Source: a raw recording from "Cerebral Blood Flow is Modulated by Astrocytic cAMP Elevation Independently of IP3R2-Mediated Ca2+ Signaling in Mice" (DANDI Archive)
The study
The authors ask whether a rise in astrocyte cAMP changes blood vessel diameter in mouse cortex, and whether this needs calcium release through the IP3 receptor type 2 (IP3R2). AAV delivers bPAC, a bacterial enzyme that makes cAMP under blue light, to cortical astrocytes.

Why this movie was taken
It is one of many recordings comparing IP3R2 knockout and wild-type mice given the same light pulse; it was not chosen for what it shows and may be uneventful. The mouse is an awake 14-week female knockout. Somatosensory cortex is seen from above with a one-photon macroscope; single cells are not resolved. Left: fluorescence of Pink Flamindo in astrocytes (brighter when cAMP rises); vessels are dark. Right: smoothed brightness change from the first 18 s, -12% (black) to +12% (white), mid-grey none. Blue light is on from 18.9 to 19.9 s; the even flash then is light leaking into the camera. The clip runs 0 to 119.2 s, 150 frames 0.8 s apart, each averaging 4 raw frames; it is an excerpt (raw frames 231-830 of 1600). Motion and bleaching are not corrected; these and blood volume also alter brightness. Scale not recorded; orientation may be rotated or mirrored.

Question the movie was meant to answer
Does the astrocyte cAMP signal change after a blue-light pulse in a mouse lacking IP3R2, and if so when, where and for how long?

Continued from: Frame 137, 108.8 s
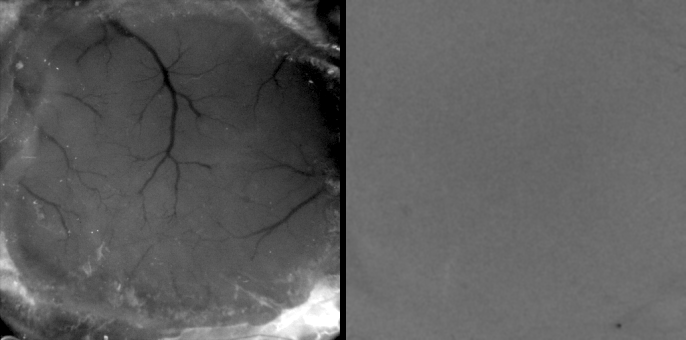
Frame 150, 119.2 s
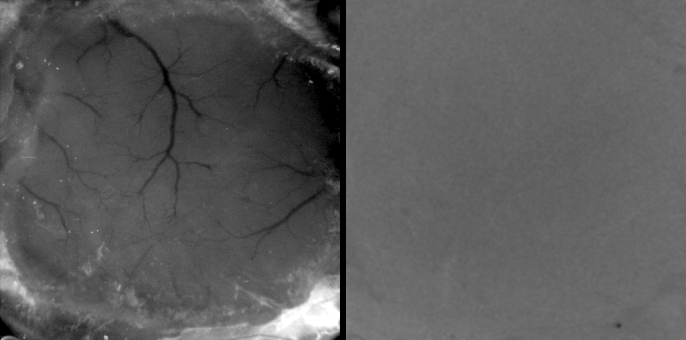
The knockout astrocytes give no sign of renewed cAMP production up to 99 s after the pulse. The cortex stays roughly one and a half to three percent below its starting level, and the area that answered the light does not reappear. The middle is again very slightly dimmer than its surroundings at 119.2 s, within the earlier reversible swings, so this need not mean a cAMP undershoot.

The vessels keep pulsing more weakly. A faint bright line appears along a small edge vessel at 112.0 s, and the cortex brightens at 112.8 s before both fade by 113.6 s. At 115.2 s the central vessel turns faintly bright again as the whole window brightens by about half a percent, and by 116.0 s both have reversed. These smaller events resemble the earlier shared pulsations in blood content but are too irregular to confirm a vasomotion rhythm.

Overall, the movie fits a cAMP rise without IP3R2, near its full height within a second of the light, held for roughly 15 s and fading over about the next 50 s, last between the central vessel's forks and the large edge vessel. Sensor photoactivation still needs a control without bPAC, bleaching could hide a small remainder, and no lasting diameter change is established.

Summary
BPAC turns blue light into cAMP inside cortical astrocytes, bypassing receptors and IP3R2; Pink Flamindo reports the rise and phosphodiesterases remove the cAMP. Before the pulse, the awake cortex varied by only a few percent, with brief vessel-shaped flicker. Light leak hid the tissue response at 18.9 to 19.9 s and may still contribute at 20.0 s. At 20.8 s the cortex beyond the central vessel's forks already stood about 11% above baseline, and it stayed at 11 to 12% until about 36 s. A brief maximum near 12.7% at 29.6 s was shared by weakly responding cortex and lighter vessels, so it was probably a fall in blood absorption. A plateau fits lingering bPAC activity balanced by phosphodiesterases. The signal then fell to about 6% at 50.4 s, when cortex between the forks and the large edge vessel became the brightest, and that area reached 1% at 79.2 s. It last stood out faintly at 88.8 s and was gone by 94.4 s. By 119.2 s the cortex lay two to three percent below baseline, perhaps through bleaching or blood volume. Vessel traces came and went without measurable lasting widening of the central trunk; the dark trace after the light mostly followed the tissue signal, as sensor-free blood would.

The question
Yes for the signal, with limits on its cause. The Pink Flamindo signal rises after the pulse in this knockout, consistent with cAMP production that does not require IP3R2. Onset is hidden by the flash; the signal is clear from 20.8 s, holds until about 36 s, has fallen by half at about 55 s beyond the forks and fades by about 90 s. It covers most of the cortex, strongest at first beyond the forks. The 26.4, 35.2, 50.4 and 79.2 s views show this best, against the flat start at 0.0 s. Two wild-type recordings given the same light reach about 10 to 12% and fall by half at about 58 to 61 s, so no gross difference is apparent, but so few animals cannot show whether IP3R2 loss alters size or timing. None lacks bPAC. Blue light alone changed Pink Flamindo little in cultured cells (PMC5544736), which makes photoactivation less likely here without excluding it. Shared dimming makes the exact end uncertain.

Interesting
First, the last signal is not centred where the early one was. Until about 48 s the brightest cortex lies just beyond the forks; from about 50 s it lies between them and the large edge vessel, an area that began weaker. Their half-fall times are about 54 and 59 s, and another recording of this mouse shows the same order. Clearance or bPAC shut-off therefore probably differs locally. Confidence is moderate, because uneven blood volume or bleaching could contribute. Fit decay across repeated pulses, map bPAC and light, and inhibit phosphodiesterases.

Second, the signal holds for about 15 s after light ends instead of decaying at once, suggesting that synthesis outlasts illumination; in neurons, currents driven by bPAC after a brief flash took about 10 s to fall by half (PMC8522238). Confidence is moderate, since slow breakdown or slow sensor release could also hold it. Vary pulse length, compare tissue lacking bPAC, and record a cAMP-insensitive sensor with haemoglobin correction.

Third, vessels and tissue brighten together repeatedly, including at 14.4, 52.0, 81.6, 88.0, 95.2, 100.8 and 105.6 s, while the central trunk neither broadens nor moves more than a small fraction of its width. Changing blood absorption explains this better than defocus, and it also occurs before the light. Confidence is moderate for a blood origin and low for constriction, because no narrowing is resolved. Track pupil and locomotion, and measure labelled-plasma vessel diameter.

